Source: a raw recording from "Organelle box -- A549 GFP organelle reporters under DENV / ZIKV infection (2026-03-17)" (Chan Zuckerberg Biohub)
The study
Live A549 human lung adenocarcinoma cells, each well carrying one GFP-tagged organelle marker, were imaged in 3D on a spinning-disk confocal every 6 h in two uninfected wells, one Dengue-virus well and one Zika-virus well. Filming began a few hours after virus was added to the infected wells; no dose is given.

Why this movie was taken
It is one field of an uninfected control well (A5), a comparison for infected fields with the same marker, layout and fixed contrast. It is one of many routine fields, not chosen for what it shows. Left: GFP-tagged G3BP1, a marker for stress granules, as a maximum projection that may not span the cells' whole depth, gamma 0.7; the brightest parts can saturate. Right: label-free phase of the same field, one plane. 0.353 µm per pixel. Only 5 frames, at 0, 6, 12, 18 and 24 h after the first, so cells can move, divide or detach unseen between frames. No correction for bleaching, drift or focus; machine-predicted channels are not shown.

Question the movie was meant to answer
Without virus, how are G3BP1-GFP, cell shape and cell number distributed in this field, and do they change over 24 h?

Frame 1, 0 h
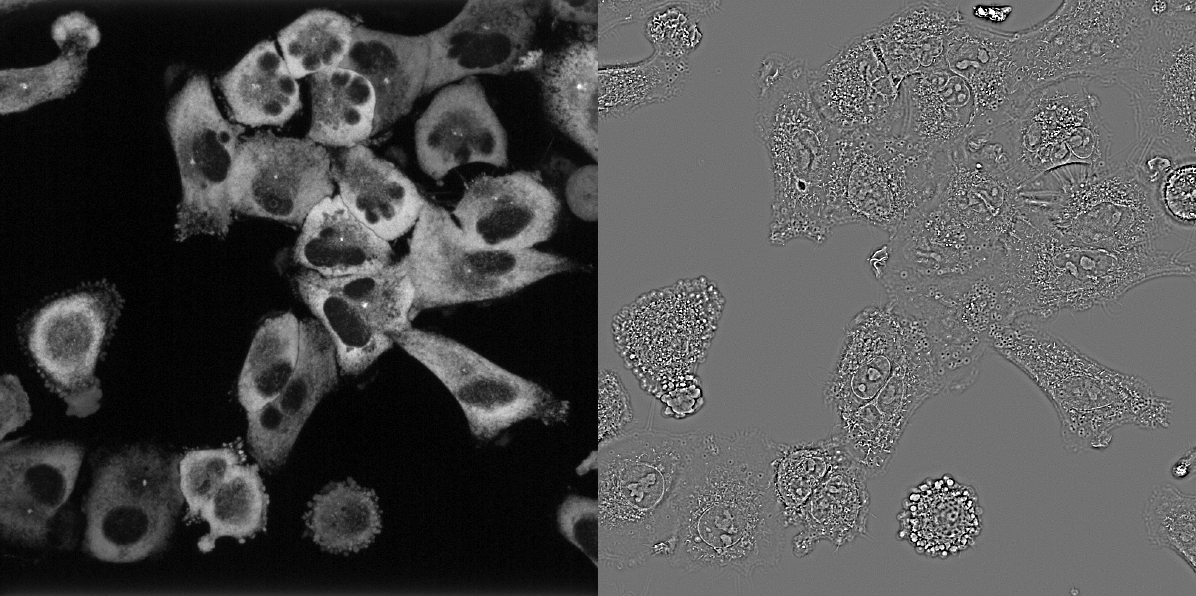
These A549 cells are holding G3BP1 in its dispersed, unstressed form. G3BP1 is an RNA-binding protein. In other work, it condenses untranslating mRNA into stress granules when translation initiation is limited (PMC10830107), and otherwise stays soluble in the cytoplasm. Flaviviruses, including dengue and Zika, are reported to restrict this response (PMC6613768), so this uninfected well asks what G3BP1, cell shape and cell number do over 24 h without virus.

Here G3BP1-GFP fills the cytoplasm and is largely excluded from nuclei, and no cell carries the many scattered granules of a typical stress response. Several cells have one compact bright spot, often beside the nucleus. One spot per cell suggests a centrosome-associated pool or small aggregate rather than a stress response, but no second marker tests this. Cytoplasmic level varies between neighbours, probably through differences in expression and cell thickness.

The epithelial-like cells form a loose island with free space around it, and some extend ragged, probably protrusive or retracting, margins. Several nuclei are deeply lobed or appear multiple, suggesting abnormal earlier divisions. The population is probably cycling: a cell cut by the field's edge is a smooth ball with uniform G3BP1-GFP and no nuclear shadow, as in mitosis, and one spread cell has a mottled nucleus without clear nucleoli, as in prophase. A few other cells are covered in blebs; the isolated round one could be leaving mitosis, detaching or dying, which one frame cannot separate.

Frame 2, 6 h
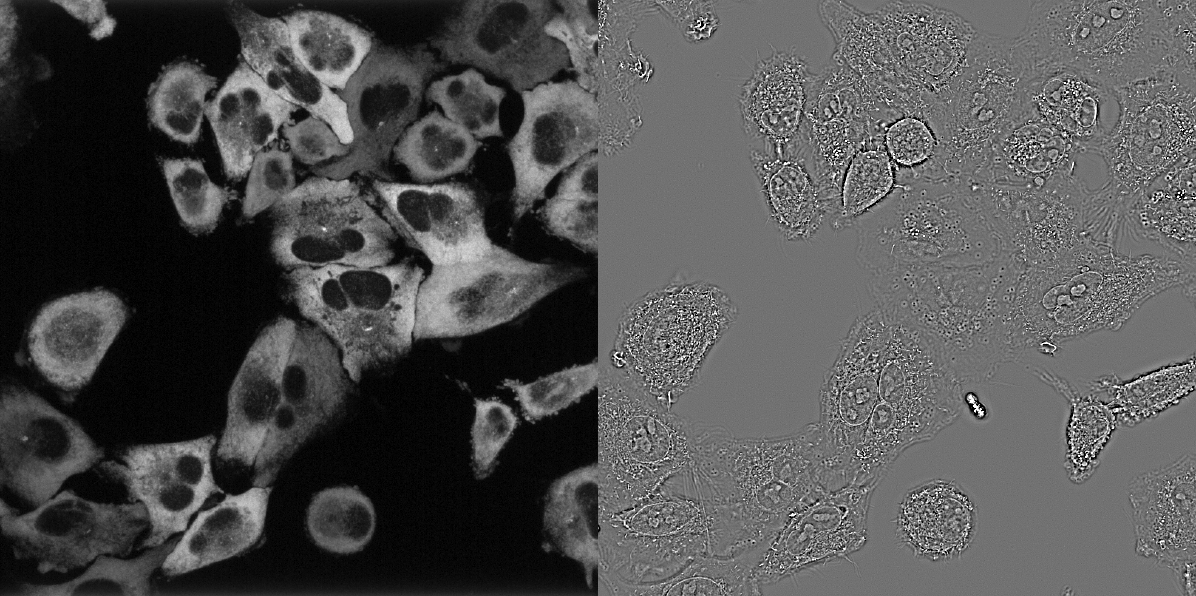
The uninfected cells are spreading, moving and dividing, while G3BP1 stays dispersed: the cytoplasm remains smoothly filled, with no scattered granules. Compact spots persist, and in one binucleate cell the spot is now a short bar on the other side of the nuclei. This fits a centrosome-associated pool, but remains untested.

Smaller paired cells now occupy places where larger single cells lay. Inside the island, two rounded cells touch where the cell with the mottled nucleus was, each with a small, faint nuclear shadow. They look like daughters that have just left mitosis and not yet flattened. A pair at the island's outer margin is still joined by a thin strand, and a narrow, detached pair lies where an elongated cell was. Migration could create some pairs and no metaphase was caught, but so many together makes division the likelier cause.

Blebbing has changed hands. The large lone cell has smoothed its edge, cells where the blebbing pair lay are flatter, and the isolated round cell has lost most of its blebs and shows a nucleus, arguing against completed death, yet has not spread. The detached pair is now densely blebbed, which fits daughters respreading after division but could also be retraction.

Deeply lobed nuclei remain common. One cell with a multilobed nucleus has been replaced by two smaller neighbours with multilobed nuclei, so the trait has probably passed through a division.

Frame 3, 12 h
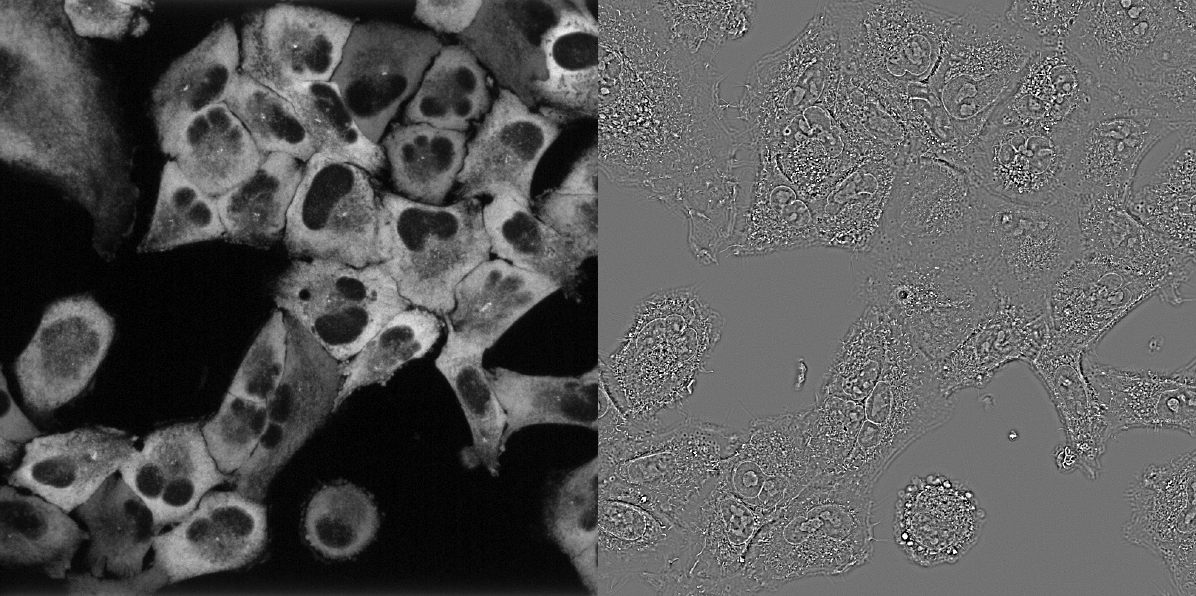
The uninfected A549 cells are knitting into a tighter epithelial-like sheet and adding cells by division. The clearest case sits beside a dim binucleate cell: its brighter partner, which had one smooth oval nucleus at 6 h, is now two cells within much the same outline, separated by a straight new border. They are very probably its daughters, already flat, although the mitosis itself fell between frames. Both have lobed nuclei, so lobing can probably arise as the nucleus re-forms after mitosis. Two other neighbouring cells have kept their multilobed nuclei since 6 h.

The small pair at the island's upper margin and the two rounded cells beside it appear to have flattened into it, and neighbours now meet along close borders where there were gaps. Spreading, migration and probably cell-cell adhesion would together produce this. The detached pair has lost its blebs and reached the island, and a very large, thin cell has entered the field near the island's upper margin.

G3BP1 remains dispersed, so crowding, movement and division have not provoked a visible granule response. Some cells show a loose cluster of specks rather than one spot, often in the concavity of a bent or lobed nucleus. That position still fits the centrosome region, but the cluster weakens the idea of a single compact structure.

The isolated round cell is blebbing again without spreading: its cortex remains unstable, but death is not established.

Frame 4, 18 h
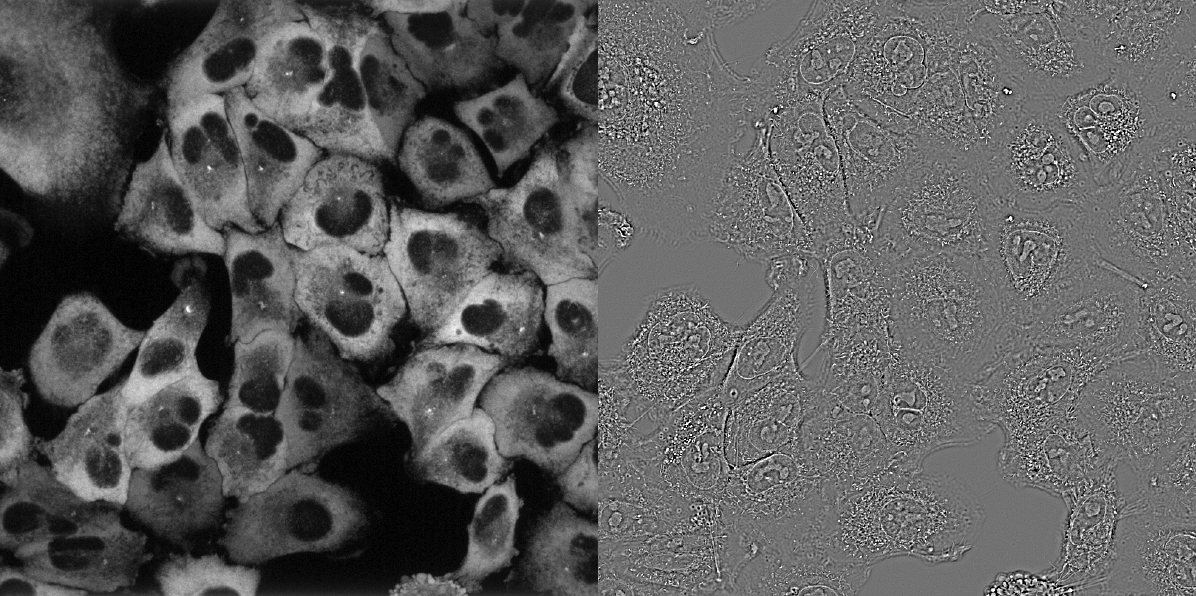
The uninfected cells are filling the space around the island by migrating and rearranging within it. A group of three cells, including a dim binucleate one, has stayed together while neighbours shifted around it and another cell now lies between the trio and the upper island. The formerly lone large cell now reaches a neighbour through a narrow protrusion. Crowding has increased, but no mitosis is visible, so division and immigration cannot be separated.

G3BP1 remains diffuse, with no scattered granules. Compact spots are clearer in several cells: one lies between two nuclei, another between the nucleus and an elongated cell's drawn-out end. Both positions are compatible with a centrosome-associated pool, though focus may affect their brightness.

The isolated round cell is gone from its place. A spread cell with a smooth nucleus lies nearby, but a blebbing cell has also appeared at the lower edge of the field; either could be it, so recovery is not established.

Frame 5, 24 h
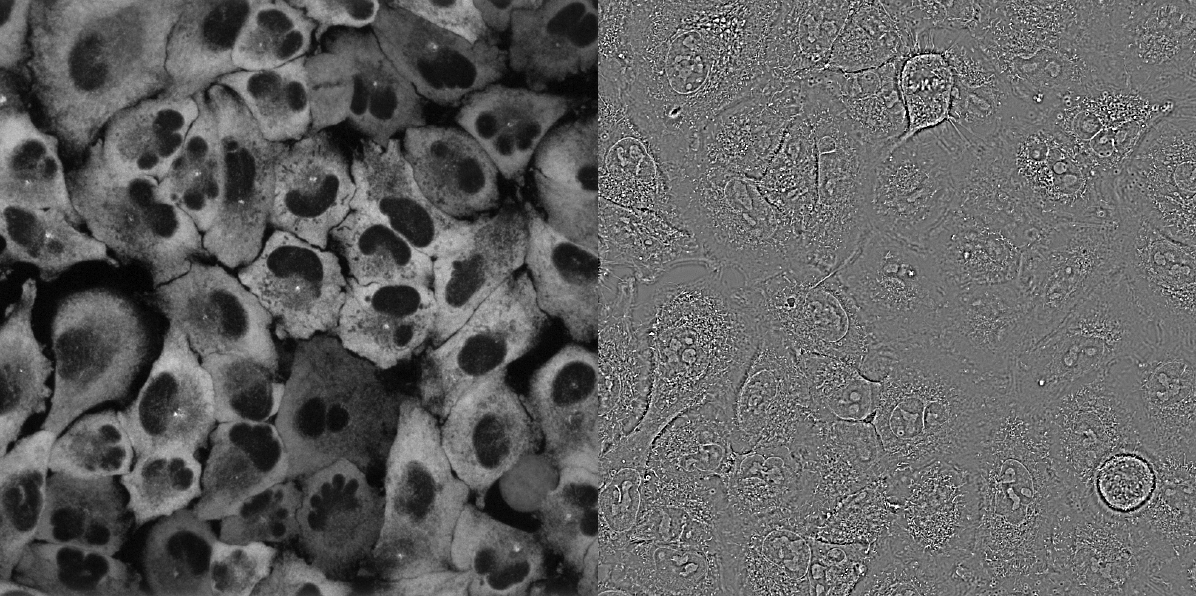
The uninfected A549 cells have almost closed the sheet: cells now occupy most of the former gaps and meet along narrow borders. About 54 cells or parts of cells fill the field, against about 30 at the start, yet the average ground covered per cell has not shrunk. More cells, rather than smaller ones, have therefore closed the gaps, through division and probably immigration. The large cell that once stood alone still borders a gap, now with a broad, smooth front and a tapering rear, suggesting polarised migration.

Two cells have rounded up in phase. The upper one is very probably in metaphase: it has retraction fibres and a row of dark bodies, and G3BP1-GFP is excluded from a straight band about 12 µm long at the same place, as expected where condensed chromosomes leave little room for cytoplasm. The lower one is a smooth ball with uniform, dim G3BP1-GFP and no visible nucleus. It is probably mitotic too, though without a DNA marker, detachment or death remains possible. Neither shows granules.

Lobed, multiple and unequal nuclei remain common, including one flower-shaped nucleus. Faulty chromosome segregation, failed cytokinesis or uneven nuclear re-formation after mitosis could produce them.

G3BP1 stays dispersed, with only perinuclear specks, so neither crowding nor abnormal nuclei brought visible stress granules at the sampled times.

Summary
Uninfected A549 cells turned a loose island into a nearly closed sheet while G3BP1-GFP stayed dispersed in the cytoplasm. In other work, G3BP1 condenses untranslating mRNA into stress granules when translation initiation is limited (PMC10830107). No cell here showed scattered granules at any sampled time.

At 0 h the island was ragged, several cells were blebbing and one edge cell looked mitotic. By 6 h small pairs, probably daughters, had appeared, one still rounded and another densely blebbed. By 12 h one cell had very probably become two beside its dim binucleate neighbour, other pairs had flattened, neighbours met along closer borders and a very large, thin cell had entered. By 18 h cells had rearranged and filled much of the gap, and the isolated round cell had left its place. By 24 h the sheet was almost closed and one cell was very probably in metaphase.

Division, spreading and migration closed the sheet, but six-hour sampling cannot apportion their roles. Lobed and multiple nuclei were common throughout, and compact perinuclear G3BP1 spots persisted.

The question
Largely answered for this field. In all five frames G3BP1-GFP fills the cytoplasm, is largely excluded from interphase nuclei and varies between neighbours, and its typical cytoplasmic level stays level over 24 h. Only small, often juxtanuclear spots stand out. Some cells in dengue and Zika fields imaged the same way carry scattered granules by 12–24 h, so this imaging can reveal them; brief episodes between frames could still be missed.

Cell shape changes clearly: ragged, isolated or blebbing cells at 0 h give way to flattened, closely apposed, often polygonal cells by 12–24 h, without a fall in average area per cell. Cell number rises from about 30 to about 54, counting cells cut by the edges. Division contributed, but immigration cannot be excluded. One field cannot define the control population, and nothing reports which cells in the infected wells carry virus.

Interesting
Abnormal nuclei: lobed, paired and unequal nuclei recur, with a flower-shaped one at 24 h. Two apparent daughters had lobed nuclei at 12 h where one smooth nucleus lay at 6 h, pointing to faulty segregation or nuclear re-formation after mitosis; failed cytokinesis could explain binucleate cells. Lobed nuclei in the first frame and in other uninfected fields make a pre-existing trait of this line likely, although imaging could add to it. Confidence in the shapes is high, in the cause low to moderate. Film H2B and lamin markers every few minutes, with unimaged and parental controls.

Juxtanuclear G3BP1 spots: one spot or a loose cluster often lies beside or between nuclei. This could be a centrosome-associated pool, an aggregate of tagged protein or a small RNA granule. Confidence in the position is moderate, in its identity low. Stain pericentrin, poly(A) RNA and endogenous G3BP1, and test cycloheximide and nocodazole.

Reversible blebbing: a cell that appears to be the same isolated round one blebs at 0 h, is nearly smooth at 6 h and blebs again at 12 h. Unstable cortical contractility with poor adhesion is plausible, and slow death is not excluded. Confidence is moderate. Combine rapid imaging with a caspase reporter and ROCK inhibition.

